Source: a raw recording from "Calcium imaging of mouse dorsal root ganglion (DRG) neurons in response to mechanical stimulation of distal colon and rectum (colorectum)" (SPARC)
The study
The authors image sensory neurons in mouse dorsal root ganglia (DRG) still connected to the distal colon and rectum, to characterise colorectal afferents' responses to mechanical and chemical stimuli and map where the neurons lie.

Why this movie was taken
It is one of many recordings across ganglia and animals, and was not chosen for what it shows. It films a live ex vivo L1 DRG from a male mouse (9.4 weeks, saline group). VGLUT2 neurons express GCaMP6f (brighter when calcium rises); only a small share of a ganglion's neurons serve the colon. The stimulus, read from the file name, is probably graded colorectal distension (steps from 15 to 60 mmHg); onset times are not recorded. Top: widefield fluorescence, reduced in size. Bottom: the same field, aligned, showing each spot's rise over baseline relative to its surroundings (black none, white 4%), lightly smoothed in space and time. It hides field-wide changes; focus shifts, movement or debris can light it up, and rings or crescents when tissue shifts are probably dust. There are 175 frames, 0 to 34.8 s (about 0.2 s apart), one kept in 20, so brief events can be missed. Scale unknown.

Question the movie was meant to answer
Do any neurons in this ganglion change their calcium signal during the recording, and if so where, when and for how long?

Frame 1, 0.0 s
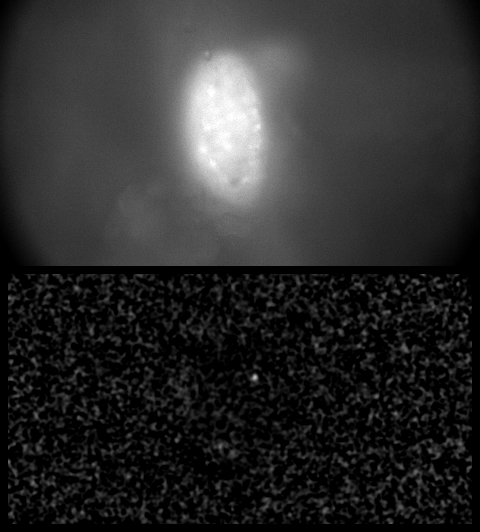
The L1 dorsal root ganglion holds the cell bodies of sensory neurons whose peripheral axons run to body targets and whose central axons enter the spinal cord. Only a small minority of them serve the colon. In such afferents, stretch of the gut wall is known to open mechanically gated channels in the endings. If this triggers spikes that reach the soma, voltage-gated calcium channels open there, calcium binds GCaMP6f and the cell brightens, then fades over a second or so as pumps and buffers clear the calcium. The experiment probably asks which VGLUT2 neurons fire as the colon is distended in pressure steps, though the onset is unmarked.

The ganglion is the bright oval, its packed somata blurring together, with some brighter cells standing out, especially along one long margin. Resting brightness reflects reporter amount and depth as well as calcium, so these cells are not necessarily active. Most of the ganglion shows no local rise above baseline, but one soma-sized spot near that margin already does. It is probably a neuron with raised calcium, either spontaneously active or already driven by the stimulus; a single frame cannot say which, nor rule out a slight focus shift. A fainter patch toward one pole is barely above noise.

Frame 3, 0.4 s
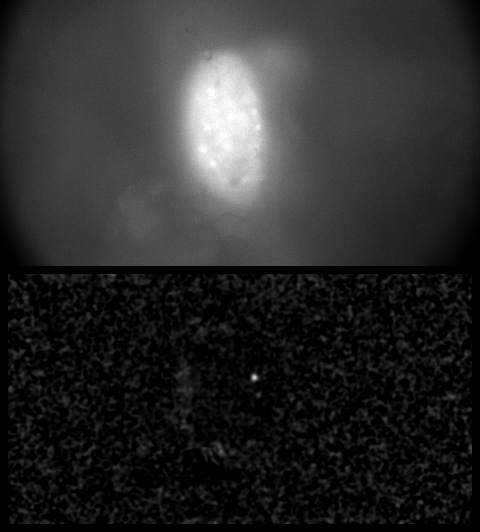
One neuron near the ganglion's margin keeps its calcium above baseline, while no other soma clearly joins it. Its signal stays in the same place for 0.4 s and is perhaps slightly stronger now, matching one of the bright marginal cells. That makes random noise unlikely, although smoothing in time links neighbouring frames. The signal fits a soma in which spikes have let calcium in faster than pumps and buffers remove it. However, GCaMP6f can stay bright for several hundred milliseconds after a short burst, so this does not yet show continued firing. Nor can it be tied to distension, as the rise began before the recording or at its start.

The opposite margin now shows a weak, diffuse band, and the faint patch toward the pole has become streaky. Both follow the ganglion's edge rather than the outline of a soma, so the tissue has probably shifted slightly; the earlier patch is better read that way than as a possible neuron.

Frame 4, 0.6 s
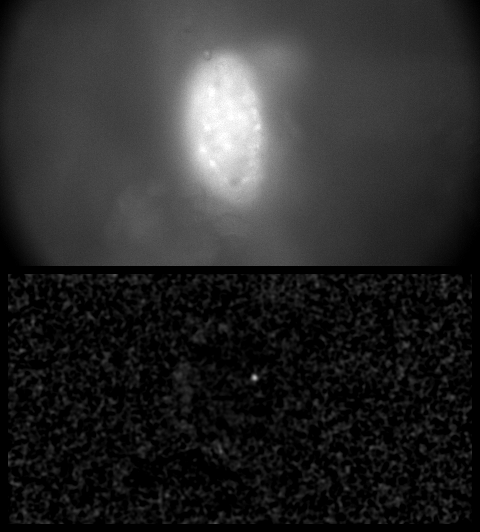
The same marginal neuron still holds its calcium above baseline, and no other soma has joined it. Its signal is slightly weaker than at 0.4 s, which could be the start of a decay as pumps and buffers begin to outpace calcium entry. The drop is small, but the other bright somata on both margins keep their contrast, so a change of focus is an unlikely cause; noise remains possible. A soma that had stopped firing should keep fading over the next second or so, while one receiving further spikes should level off or climb again.

The weak band along the opposite margin still follows the ganglion's edge, which supports tissue movement rather than a group of active neurons. With only one soma raised and no new onset, nothing so far shows afferents being recruited by distension.

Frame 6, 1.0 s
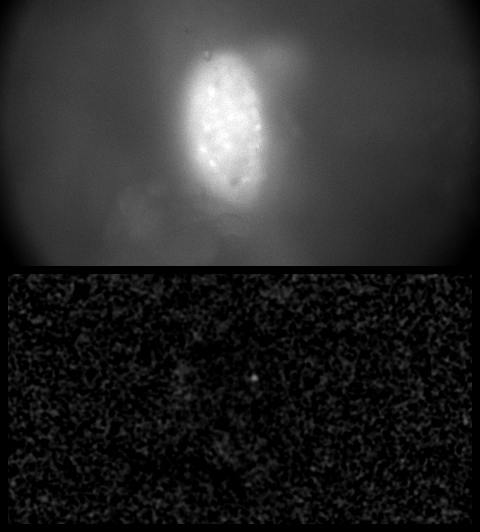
The marginal neuron's calcium signal is falling towards baseline, as expected if entry has slowed and pumps and buffers are now clearing the excess. Its rise drops clearly between 0.6 and 0.8 s, then stays about level to 1.0 s, still well above the surroundings. This supports the decay suspected earlier. The levelling could mean a slow tail of clearance, a few further spikes, or just smoothing and noise; two samples cannot separate these.

A focus change is unlikely, because the other bright somata along both margins keep their contrast while this one alone dims. The loss is therefore better read as calcium leaving this cell's cytosol.

No second neuron has joined. The band along the opposite margin keeps fading without resolving into somata, so it still fits tissue shift. There is no sign of distension recruiting afferents so far.

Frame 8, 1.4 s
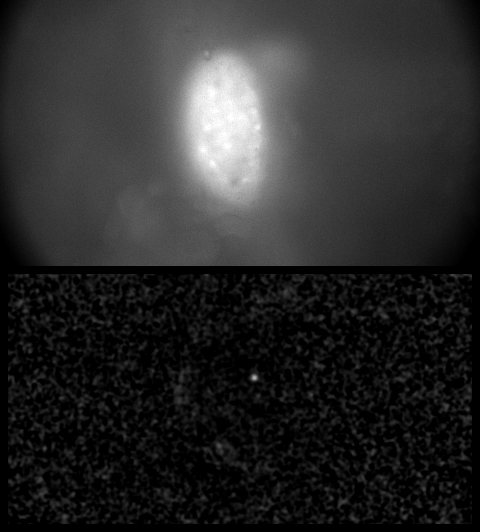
The marginal neuron's calcium is climbing again instead of continuing to clear, so entry has probably resumed faster than pumps and buffers can remove it. Its rise above baseline strengthens at 1.2 and 1.4 s without moving, from about 2% to 3% over its surroundings, and the same soma stands out a little more in the raw view. The fall described at 1.0 s was therefore a dip between two peaks about a second apart, not a decay to rest. In DRG somata one action potential is reported to raise GCaMP6f by at least 3% (PMC6513768), so two spikes or two short bursts would explain the pattern, though individual spikes cannot be resolved at this sampling.

The other bright somata hold their contrast over the same second, so focus drift does not explain the climb. The weak patches at the opposite margin and toward one pole stay diffuse, still fitting tissue shift. With a single neuron fluctuating, spontaneous firing is as plausible as a response to distension.

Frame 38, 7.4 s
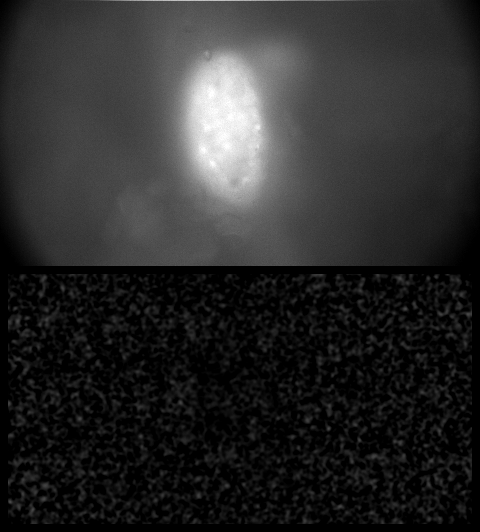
The marginal neuron has cleared its excess calcium. After its second peak its signal falls steadily from about 1.6 s and reaches the level of its surroundings by about 3.0 s, where it stays through 7.4 s. A fall lasting about 1.5 s matches the 1-2 s in which GCaMP6f returns to baseline in DRG somata (PMC6513768), so spiking probably stopped soon after 1.4 s and pumps and buffers restored the resting level.

In the raw view this soma has almost merged with the surrounding tissue, while a bright neighbour on the same margin keeps its contrast. That selective loss favours a real calcium transient over a focus change. It also suggests that much of this cell's earlier prominence was active calcium signal and not just high reporter content.

No other soma produces a transient between 1.4 and 7.4 s; the opposite margin shows only faint, diffuse flicker. If distension had begun, it has not visibly recruited a neuron here in this window.

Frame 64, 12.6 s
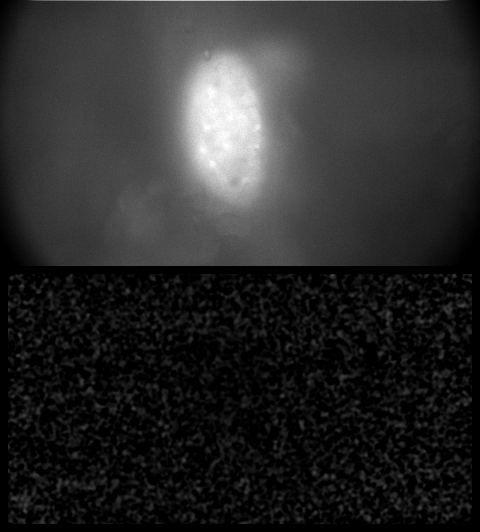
The ganglion's VGLUT2 neurons are mostly quiet: no soma produces a transient between 7.4 and 12.6 s, and the marginal neuron that was active at the start has not resumed. One smaller soma on the same margin may be an exception. It lies nearer the pole that showed the faint patch, with a bright soma between it and the first neuron. Against its surroundings it is now 1-2% brighter than in the opening seconds, too gradual a change to stand out as a spot above the flicker.

Such a creep has no spike-like onset, so slow calcium loading or low-rate firing could cause it, as could slow tissue movement. The other somata in the raw view keep nearly the same contrast, so their brightness probably reflects reporter content and depth rather than new calcium entry.

Single spikes between samples could still go undetected. Either distension has not yet reached an effective pressure, or few colonic afferents in view respond to it; without onset times, the frames cannot separate these.

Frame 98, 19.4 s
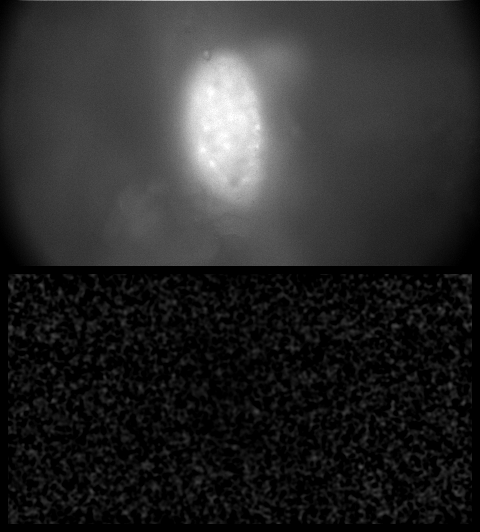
One small marginal soma keeps brightening slowly while the rest of the ganglion stays at rest. It is the cell that had begun to creep up by 12.6 s, not the neuron active at the start, which remains silent. Against its surroundings it is now 2-3% above its opening level, and from about 18 s a faint spot begins to recur at its position, though single frames barely separate it from flicker. Firing frequent enough for calcium transients to overlap would raise the baseline gradually like this; such summation is reported in DRG somata stimulated above 0.5 Hz (PMC6513768). Slow calcium loading without spikes is also possible.

No other soma gains a comparable rise, and the marginal somata are no crisper than at 12.6 s, so a general focus change is not the cause. The early transient still looks like an isolated episode.

None of this shows whether colonic afferents here are sensitive to stretch: distension may not have started, and there is no abrupt step in any soma to mark a stimulus.

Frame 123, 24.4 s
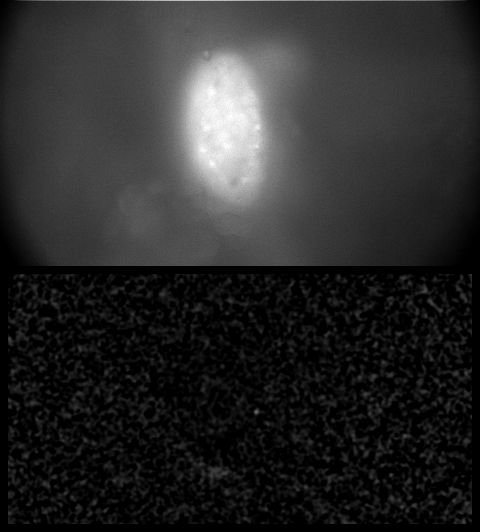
The small marginal soma that has been brightening slowly now stands out as a compact spot, about 4% above its opening level by 24 s. It is a different neuron from the one active at the start: the two lie on the same margin with a steady bright soma between them. Its spot is weak but persistent at 23.0 s and clearer by 24.0-24.4 s, as a continuing climb crosses the flicker rather than as a sudden onset. Sparse, repeated firing that lets calcium in slightly faster than pumps and buffers clear it would fit.

Focus is a weaker alternative than it might seem. The other marginal somata do not become crisper than at 19.4 s, and this cell gains light without narrowing, whereas a sharpening cell would only concentrate the light it already had. The diffuse patch that becomes evident near one pole from about 23.6 s lies at the ganglion's edge and fits tissue shift. One slowly rising soma does not establish a distension response.

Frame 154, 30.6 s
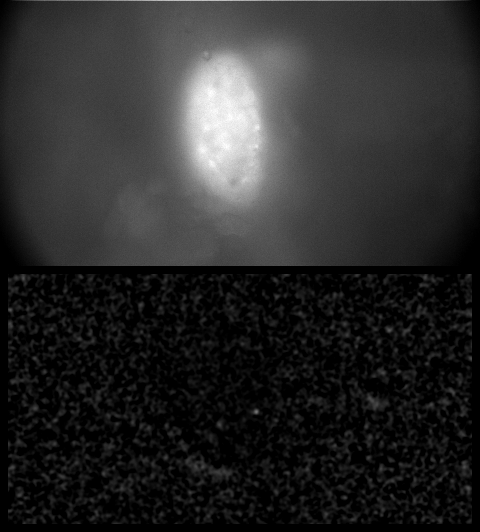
The second neuron on the ganglion's margin keeps gaining signal instead of fading, from about 4% to 4-4.5% above its opening level. It is raised in every sample from 24.4 to 30.6 s, strongest near 30.0 s, and never dips to background. GCaMP6f would have faded within a second or two of a single burst, so a calcium rise this long implies repeated or continuing entry, probably low-rate firing whose transients overlap, or a slow failure to clear calcium.

Some marginal somata look slightly softer than at 24.4 s, yet this signal persists, which weakens sharper focus as its cause. In related recordings each distension step lasted 5 s (PMC6513768); a smooth climb without steps does not resemble a response that follows pressure, although a slowly adapting afferent could fire throughout maintained stretch.

A spot inside the ganglion, already faintly recurring before 30.6 s, is a possible third cell, but its rise is only about 1% and close to the noise. The new diffuse patch lies outside the ganglion.

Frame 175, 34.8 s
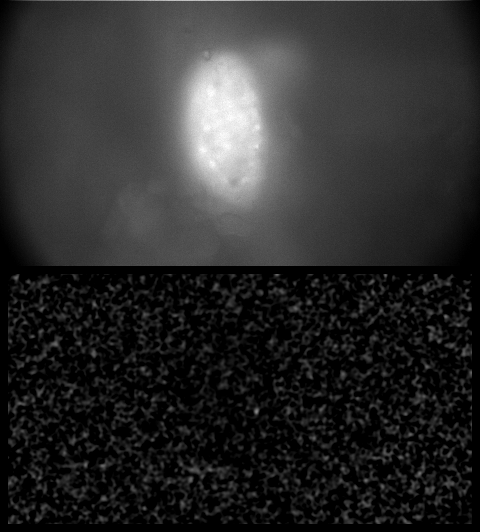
The second marginal neuron is still raised as the recording ends, about 4.5% above its opening level and with no sign of decay. The gain in light is soma-sized and as large as the first neuron's early transient, though it took most of the recording to build. The small change in its shape over the last two samples fits slight movement or noise, not a new burst. If the signal is calcium, entry has slightly outpaced clearance throughout, through overlapping low-rate spikes or slow loading of the cell; one burst would not keep GCaMP6f bright for this long. Slow tissue drift cannot be wholly excluded, since the climb is steady and never shows a sharp onset.

The faint spot inside the ganglion remains about 1% up and unproven; no other soma joins. The diffuse band near one pole fades without resolving into cells, as tissue shift would.

Overall, the movie shows one early transient, gone by about 3 s, and a second neuron that brightens slowly across the recording. Neither can be assigned to distension without onset times.

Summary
The ganglion houses sensory somata whose endings can turn gut-wall stretch into spikes. Spikes reaching a soma open calcium channels, so GCaMP6f brightens, then dims as pumps and buffers clear the calcium. Almost all VGLUT2 neurons stayed near baseline.

One marginal neuron had raised calcium at 0 s. It peaked at 0.4 s at 4-5% over its surroundings, dipped at 0.8-1.0 s, rose again at 1.2-1.6 s and was back at background by about 3.0 s. It then stayed silent.

A second, smaller soma on the same margin, beyond a steady bright soma, brightened slowly and almost linearly. It was 1-2% up by about 12 s, visible as a recurring spot from 18-19 s, clear by 24 s and about 4.5% up at the end. Its sustained signal would need repeated or continuing calcium entry, if it is calcium.

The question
Yes, for one neuron with good confidence: a marginal soma was raised from 0 s, its onset missed, until about 3.0 s. A second neuron on the same margin, toward the pole with the diffuse patches, probably also changed. It climbed across the recording and was still raised at 34.8 s. It gained as much light as the first without narrowing or leaving a dark rim, which argues against focus or a shift, and no other soma climbed like it. Its slow, onset-free course makes it less certain to be spike-driven. A spot inside the ganglion rose only about 1% late and is unproven. Without onset times, neither change can be called a distension response, and spikes between kept frames may be missing.

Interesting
First, the second neuron's climb has no steps, whereas related recordings used 5 s distension steps (PMC6513768) and GCaMP6f there recovered in 1-2 s. Overlapping low-rate spikes, slow calcium loading in a stressed cell, or residual drift could each produce it. The pole patch does not date its onset, because the climb began well before the patch became clear. Confidence that the cell brightened is moderate to high, in any cause low. Full-rate imaging, pressure logs and a calcium-insensitive co-label would separate these.

Second, the two neurons differ in time course: one shows two peaks a second apart and clears, the other only accumulates. They could be differently adapting afferents, or unrelated to the colon. Confidence is low. Repeated pressure steps, unstimulated controls and retrograde labelling from the colon would test this.

Third, the bright soma between them shows no rise. This suggests independent activity rather than spread through neighbours, with modest confidence; in 3-month-old mice no DRG neuron was dye-coupled to other cells (PMC9916822), and this animal is younger. Full-rate imaging, and gap-junction blockers if coupling appeared, would test it.

